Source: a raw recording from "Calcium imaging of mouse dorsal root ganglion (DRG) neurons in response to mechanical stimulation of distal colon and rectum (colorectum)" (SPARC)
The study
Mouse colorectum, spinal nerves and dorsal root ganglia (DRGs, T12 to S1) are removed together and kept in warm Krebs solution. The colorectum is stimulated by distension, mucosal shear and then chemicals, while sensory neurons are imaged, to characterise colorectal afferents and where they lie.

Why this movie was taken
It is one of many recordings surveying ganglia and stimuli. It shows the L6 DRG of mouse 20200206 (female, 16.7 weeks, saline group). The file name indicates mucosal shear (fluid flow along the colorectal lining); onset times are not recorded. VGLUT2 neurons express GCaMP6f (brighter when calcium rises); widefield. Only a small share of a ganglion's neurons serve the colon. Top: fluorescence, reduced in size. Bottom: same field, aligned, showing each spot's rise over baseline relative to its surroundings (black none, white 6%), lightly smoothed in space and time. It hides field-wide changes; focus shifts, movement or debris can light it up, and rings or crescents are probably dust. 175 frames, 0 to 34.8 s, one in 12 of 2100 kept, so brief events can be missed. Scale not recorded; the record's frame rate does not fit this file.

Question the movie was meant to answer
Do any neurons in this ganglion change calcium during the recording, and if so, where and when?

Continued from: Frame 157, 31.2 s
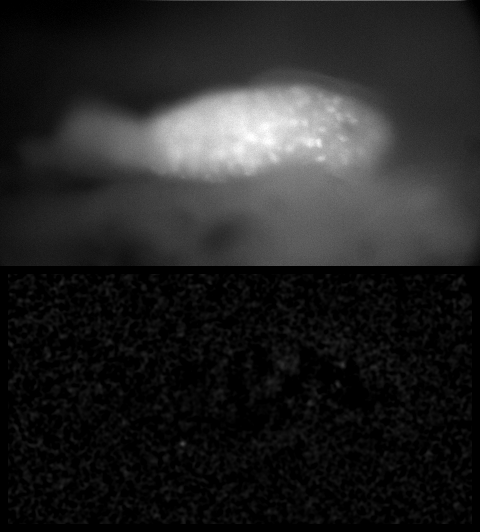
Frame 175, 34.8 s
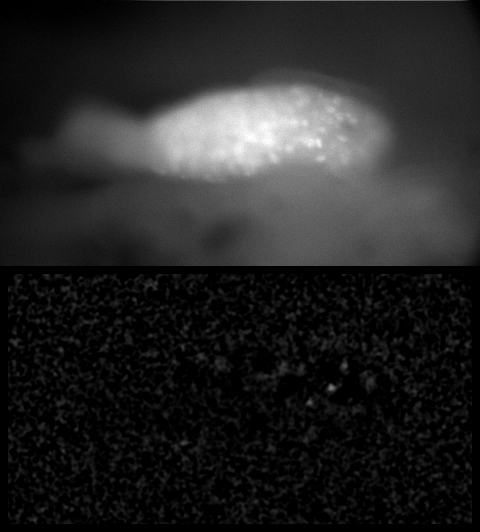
Two neighbouring somata among the well-resolved cells gain local signal and hold it to the end of the recording, making them late but uncertain candidates for calcium entry. One rises from near background at 31.2 s to a blurred spot by 31.8 s and becomes compact by about 33.0 s, then eases slightly. It is the soma that stayed bright through the first five seconds. The soma on its mid-ganglion side peaks near 33.2 s and is the one that rose and fell between 20 and 27 s, so it may fire repeatedly. Their signals are weak, about 4% at most, and areas of loss lie right beside them. The ganglion hardly moves now, but slow refocusing remains possible.

The small spot at the margin toward the narrow end stays above background to the end without a clear decay, so a small fixed offset is as plausible as sustained calcium.

Over the whole movie, the strongest event is the shared response between about 5 and 15 s: the uppermost soma and close pair, the margin soma and the mid-ganglion neuron rise, hold and decay at their own rates. Without a flow onset time, mucosal shear is their likely but unproven cause.

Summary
The L6 DRG holds sensory neuron somata whose peripheral endings include many in the colorectum. In sensory neurons generally, mucosal flow can open mechanically gated channels, and the resulting spikes can invade the soma and admit calcium, which GCaMP6f reports. From 0 to 5 s, a few somata sit slightly above baseline. From 5.2 to 5.6 s, the uppermost well-resolved soma and a close pair brighten abruptly, before the ganglion first shifts at 5.8 s. A soma at the margin toward the narrow end rises from 5.6 s to about 12% above its surroundings, declines from about 8 s and reaches background by 12.6 s. A mid-ganglion soma climbs more slowly, levels off near 7% by 8.2 s, then fades from about 10 s to haze by 18.8 s. The close pair fades by about 14 s and the uppermost soma more slowly. This fits several afferents firing during one stimulus, then clearing calcium. Later signals are weaker and harder to separate from drift and focus changes.

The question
Yes. At least five neurons probably change calcium between about 5 and 15 s: the uppermost soma, both members of the close pair, the margin soma and the mid-ganglion soma, which also brightens visibly in the fluorescence view. A soma nearer the rounded end is a weaker candidate, because it follows the ganglion's drift. Movement is a poor explanation for the five: the first rises precede the shift, signals persist when the ganglion returns, most resting somata do not change, and the mid-ganglion and margin somata show nothing at a similar displacement near 25 s. In a probable distension recording of this ganglion at the same focal plane, all five brighten again, the pair and uppermost soma in four separate steps, so they are probably colorectal afferents. One soma at 20 to 27 s is a possible later responder. Without flow onset times or a reliable frame rate, the movie cannot prove that shear caused the response, or measure latency.

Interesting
1. The same neurons seem to answer shear and distension. They could be muscular-mucosal afferents, about 18% of colorectal afferents in L6 (PMC6513768), or flow may stretch the wall and recruit muscular afferents. Moderate confidence that the cells are shared, low on the class. Recording luminal pressure during flow, or flowing at constant pressure, would separate these.

2. Adaptation may depend on the stimulus. The margin soma stays raised for several seconds here, yet in the distension recording it brightens only briefly at the start of the later steps, while one of the pair stays up and grows across steps. Flow may keep renewing the stimulus at its ending. Low to moderate confidence. Timed flow at several rates with motion-corrected traces would test this, and tetrodotoxin plus a blocker of resistant sodium channels should abolish true responses.

3. One soma near the well-resolved cells brightens at 20 to 27 s and again near 33 s. It could fire irregularly, or focus could drift. Low confidence. A calcium-insensitive reference fluorophore and a no-flow recording would separate these. A published version of this preparation bathes the tissue in nifedipine (PMC6513768); if that was so here, strong gut contractions are an unlikely source of movement, and somatic calcium would enter mainly through channels other than L-type.

